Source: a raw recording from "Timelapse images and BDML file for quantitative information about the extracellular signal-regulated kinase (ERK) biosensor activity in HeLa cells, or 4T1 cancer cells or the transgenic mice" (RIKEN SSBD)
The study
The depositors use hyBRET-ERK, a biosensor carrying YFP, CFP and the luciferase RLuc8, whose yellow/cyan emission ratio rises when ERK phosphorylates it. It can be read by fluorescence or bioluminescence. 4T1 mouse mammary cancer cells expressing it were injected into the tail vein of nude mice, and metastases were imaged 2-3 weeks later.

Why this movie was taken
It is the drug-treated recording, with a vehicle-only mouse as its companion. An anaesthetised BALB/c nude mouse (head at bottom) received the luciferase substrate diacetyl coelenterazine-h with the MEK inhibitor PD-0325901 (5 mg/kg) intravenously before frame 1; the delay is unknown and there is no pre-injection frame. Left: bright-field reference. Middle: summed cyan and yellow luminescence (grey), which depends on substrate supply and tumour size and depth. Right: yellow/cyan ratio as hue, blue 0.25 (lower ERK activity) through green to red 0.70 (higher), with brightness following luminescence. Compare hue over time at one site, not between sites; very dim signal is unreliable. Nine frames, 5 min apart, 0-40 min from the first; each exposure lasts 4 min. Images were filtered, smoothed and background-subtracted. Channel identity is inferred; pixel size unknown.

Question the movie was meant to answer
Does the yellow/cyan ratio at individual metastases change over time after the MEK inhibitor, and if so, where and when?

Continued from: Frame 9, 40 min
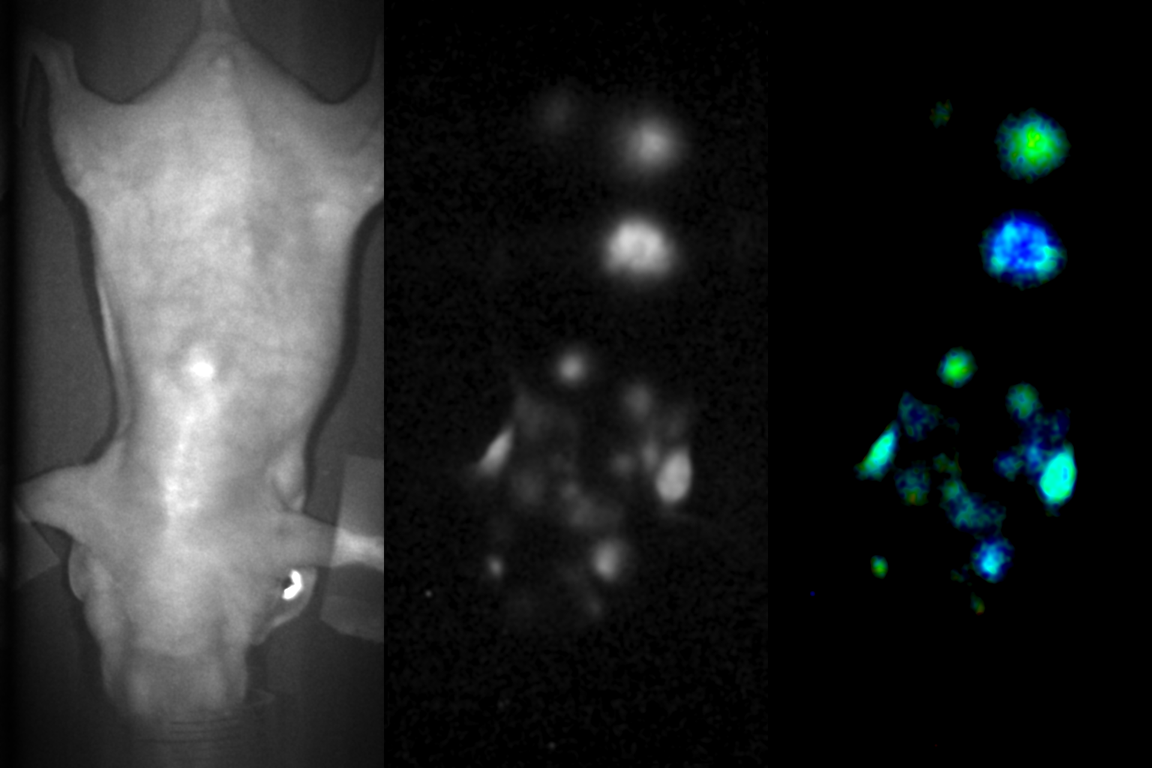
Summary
4T1 metastases throughout the mouse signal through Ras–RAF–MEK to ERK, which phosphorylates hyBRET-ERK and raises its yellow/cyan ratio. Blood-borne substrate lets RLuc8 power the sensor, while PD-0325901 blocks MEK, so phosphatases should strip ERK and the sensor and the ratio should fall. At 0 min, the cores of the mid-trunk and most tailward bright colonies had high ratios (about 0.6), and the chest-flank and neck-side colonies were intermediate (about 0.45–0.5). All of them fell within the first 5 min and again by 10 min, most sharply in the mid-trunk and tailward cores. The decline continued more slowly, with a last small step by 25 min. From 25 to 40 min, well-lit colonies stayed near their new levels without a convincing rebound, probably because residual phosphorylation balanced phosphatase activity. Luminescence dropped to about half by 5 min and nearly levelled off from 10 min.

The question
Yes: the ratio falls at individual metastases, by about 0.1–0.15 in all at the well-lit, stationary sites, mainly over the first 10 min, with a smaller decline to about 20–25 min and a plateau to 40 min. The 0, 10 and 20 min frames show this best in the mid-trunk, most tailward bright, chest-flank and neck-side colonies, and the 30 and 40 min frames show the plateau. The brightest hindquarter colony also falls but moves, so it is weaker evidence. Dim foci cannot be judged. The vehicle mouse supports MEK inhibition as the cause: over the first 10 min its unsaturated foci move in both directions with no common fall, and by 30 min the typical change is only about −0.02, although two of ten foci fall by 0.07–0.09. The attribution is still not complete. There is one animal per condition, luminescence follows a different course in the two mice, the vehicle's last frame is too dark to use, and no frame shows the pre-injection level.

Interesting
First, colonies may respond at different speeds. The mid-trunk core completes more than four fifths of its fall by 10 min, whereas the two flank colonies complete only about half of theirs; the small isolated focus near the shoulder also stays fairly high at 10 min and is lower at 20 min. Slower perfusion or drug entry could explain this. My confidence is moderate for the bright colonies and low for the dim focus, because each frame is a single noisy sample. Per-colony decay fits with a perfusion tracer, then drug and phospho-ERK measurements in excised tumours, would test it.

Second, the brightest hindquarter colony moves headward by nearly half its own width by 30 min, and also shifts sideways and changes outline, while its neighbours stay nearly still. I am confident it moves, but only guess that it lies on bowel or another mobile abdominal organ. Tomography or necropsy would locate it; an ERK-insensitive sensor would show how motion affects the ratio.

Third, luminescence nearly plateaus from 10 to 40 min. The diacetyl form of coelenterazine-h is reported to resist auto-oxidation and provide a constant supply of substrate (PMC8533351), probably as tissue esterases release the active molecule. Confidence is high for the plateau here but low for the cause, since the vehicle mouse received the same substrate and its light almost vanishes by 40 min. Blood substrate measurements or unprotected coelenterazine-h would test it.

